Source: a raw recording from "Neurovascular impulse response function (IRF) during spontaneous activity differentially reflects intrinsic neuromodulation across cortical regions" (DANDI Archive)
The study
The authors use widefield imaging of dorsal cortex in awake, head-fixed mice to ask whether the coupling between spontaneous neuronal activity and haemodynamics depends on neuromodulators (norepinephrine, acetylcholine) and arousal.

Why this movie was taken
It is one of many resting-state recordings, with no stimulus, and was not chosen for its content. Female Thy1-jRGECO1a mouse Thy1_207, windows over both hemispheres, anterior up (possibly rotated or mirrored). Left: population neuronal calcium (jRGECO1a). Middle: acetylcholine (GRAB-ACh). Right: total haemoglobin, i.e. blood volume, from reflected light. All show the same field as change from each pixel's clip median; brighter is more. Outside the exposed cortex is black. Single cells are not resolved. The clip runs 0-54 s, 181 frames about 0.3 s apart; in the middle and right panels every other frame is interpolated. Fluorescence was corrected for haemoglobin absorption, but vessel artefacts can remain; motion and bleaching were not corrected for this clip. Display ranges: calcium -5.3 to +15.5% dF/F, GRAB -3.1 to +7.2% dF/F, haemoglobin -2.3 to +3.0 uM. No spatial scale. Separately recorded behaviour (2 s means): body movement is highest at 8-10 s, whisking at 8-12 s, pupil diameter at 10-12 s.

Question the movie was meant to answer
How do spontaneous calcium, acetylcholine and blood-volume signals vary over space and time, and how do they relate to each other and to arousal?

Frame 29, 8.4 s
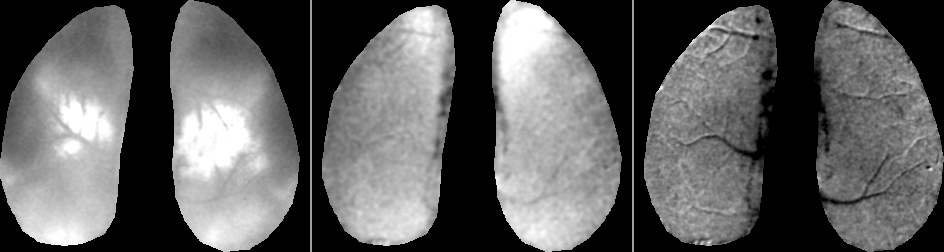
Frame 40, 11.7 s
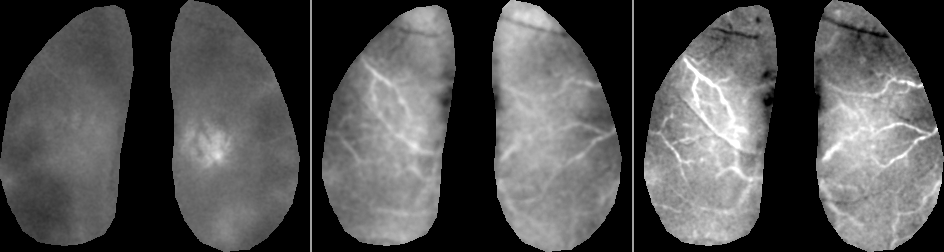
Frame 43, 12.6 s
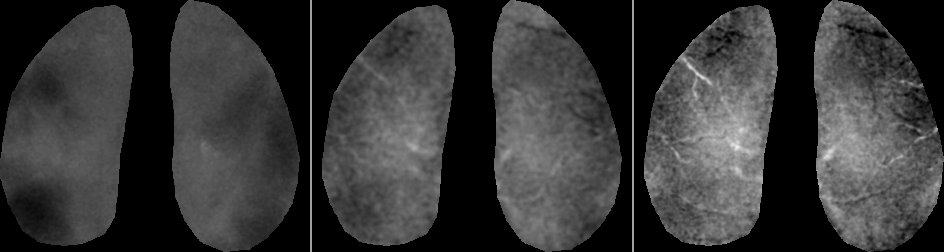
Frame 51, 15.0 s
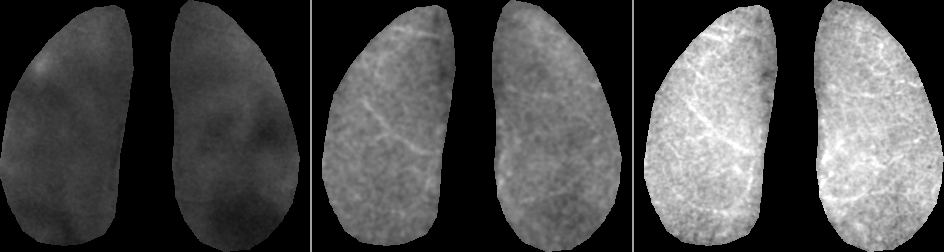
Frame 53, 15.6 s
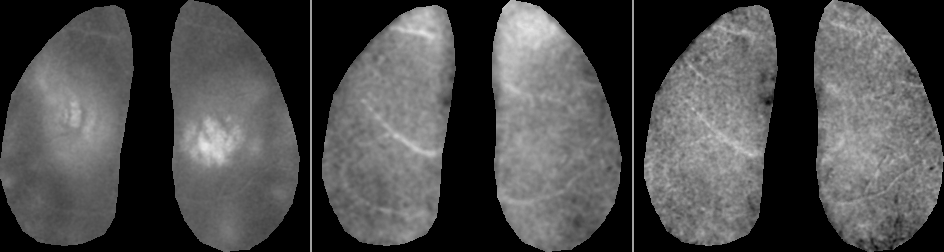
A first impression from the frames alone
Frontal blood volume falls while acetylcholine is high and mid-cortex dilates. Seen: at 10.8 s frontal haemoglobin is well below its median while frontal GRAB-ACh remains high and trees around the medial foci are filled. Notes place the depletion from 10.2 s, with a brief refill at 12.0 s and depletion again at 12.6 s. Established in other work: acetylcholine can favour dilation and noradrenaline constriction. Inference: noradrenaline may win where firing is weak, or mid-cortical dilation may take flow from frontal branches. Venous and systemic pressure changes remain alternatives.

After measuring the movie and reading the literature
Front cortex loses blood while middle cortex fills
In the three strongest activity bouts found, from two mice, the front of the cortex tended to lose blood volume for a few seconds while the middle gained it, a pattern already described for running mice and of untested cause here.

The cause could not be tested: these bouts have no norepinephrine, pressure, breathing or vessel-diameter signal, and axial motion could not be checked. The absolute frontal fall is also of a size that the ordinary global oscillation can reach. What survives is the opposition between frontal and mid cortex.

When this mouse moved and its pupil widened, calcium rose strongly in paired medial foci of mid-cortex and weakly in frontal cortex, while acetylcholine rose almost everywhere. Mid-cortex filled with blood as frontal cortex on both sides lost it. Vessel-poor frontal tissue fell from +0.53 uM at 7.8 s to -1.05 at 10.8 s; the frontal-mid gap reached about -2 uM, against an SD of 0.33 elsewhere. Clip-median subtraction cannot create this change between times, though it shifts the zero, and baseline choice alters its size from 0.9 to 0.35 uM. Interpolation limits timing to 0.6 s. The opposed signs held in 96% of 48 window choices.

Parts of the description were wrong. The refill at 12.0 s and second fall are shared by all regions, and by 12.6 s acetylcholine is back to baseline.

Under one rule, all 3 of 3 bouts above 6 SD, in two mice, show front down and mid up (-0.96/+1.21, -0.45/+0.85, -0.82/+2.54 uM), holding in 96, 90 and 88% of window choices. None of four weaker events did: in one both regions rose, in three both fell. The threshold was set afterwards. Frontal acetylcholine rose 4.2, 7.2 and 0.4%, so it does not set the sign.

Across cortex, blood volume followed local calcium (Spearman 0.72-0.88). A broad constriction overcome by local dilation would do this, and noradrenergic constriction is the study's stated conclusion. But the calcium-blood line differed between mice, its offset in the first mouse was not exceptional, and the one norepinephrine movie showed only a weak negative correlation, with mid-cortex falling too. Pressure, breathing, venous emptying or flow diversion fit nearly as well.

The pattern is not new. Zhang and colleagues reported that locomotion raises blood volume in limb somatosensory cortex while frontal cortex shows a small decrease or no change despite more firing (PMC6893036). Early venous loss at locomotion onset is published (PMC11931294), and redistribution by noradrenergic constriction is an existing hypothesis (PMC12516802). What remains is simultaneous high frontal acetylcholine in two bouts of one mouse: a good illustration of known physiology.

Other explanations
1. Arousal-related pressure, respiration, CO2 or venous emptying (about 30%). For: common 2.4 s oscillation; dark midline and frontal surface vessels; early draining-vein HbT loss at locomotion onset (PMC11931294). Against: vessel-poor tissue falls too. A systemic drop plus local dilation would look the same.
2. Flow diverted to dilating mid-cortex (about 15%). For: opposite signs in 3 of 3 strongest bouts, with the largest mid rise (+2.54) alongside a frontal fall (-0.82). Against: a longer-earlier baseline for that bout gave frontal +0.03 to +0.23, and frontal fall does not scale with mid rise (-0.96/+1.21, -0.45/+0.85, -0.82/+2.54). Flow was not measured.
3. Movement, tilt or focus artefact (about 15%). For: body movement peaks at 8-10 s; embossed veins. Against: bilateral smooth border, several seconds, similar map in another recording, contrast unrelated to in-plane displacement outside the bout (r 0.02, -0.08). Axial motion untested.
4. Acetylcholine as constrictor. Against: frontal ACh rose 3.1% in rec_16137743 with frontal HbT +0.26, and only 0.4% in rec_16137726 with frontal HbT -0.82. The GRAB panel carries vessel-shaped HbT residue (zero-lag r 0.63), so its frontal values are imperfect.

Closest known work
Nearest: PMC6893036 (opened), Zhang et al. 2019, awake head-fixed mice. Locomotion raises CBV and CBF in forelimb/hindlimb cortex, while frontal cortex shows a small CBV decrease or no change (reflectance increase, n=11, p<0.001; flow fall by response-kernel analysis, though no significant change in the CBF average, n=5) despite increased firing. Same: regions and direction. Different: locomotion, no GRAB sensors. Left as new: only that frontal acetylcholine was high at the time in 2 of the 3 bouts, both from one mouse.
PMC11931294 (opened): early HbT fall in draining and meningeal veins at locomotion onset; veins beside barrel cortex, not frontal tissue.
PMC12516802 (passages): review with the hypothesis that LC-NE constriction redistributes blood to active areas, citing Bekar et al. 2012 (PMC3519408, not available).
PMC10592480 (passages): jRGECO1a with haemodynamics; minimal net anterior-lateral frontal activation at locomotion; no frontal HbT fall in passages read.

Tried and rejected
A calcium impulse response trained outside bouts predicted no frontal fall, but its training fit was poor (r 0.21 front, 0.34 mid), so it is not used. A fixed cortex-wide offset of -0.8 uM, suggested by hand-picked windows, did not survive a fixed rule, window changes, non-bout windows or a second mouse. A frontal-only refill was rejected as a shared oscillation. Reading rec_16137726 as having no frontal fall was baseline-dependent: 88% of 48 window choices give opposite signs. Arteries and veins were not separated, only vessel-edge from vessel-poor pixels.

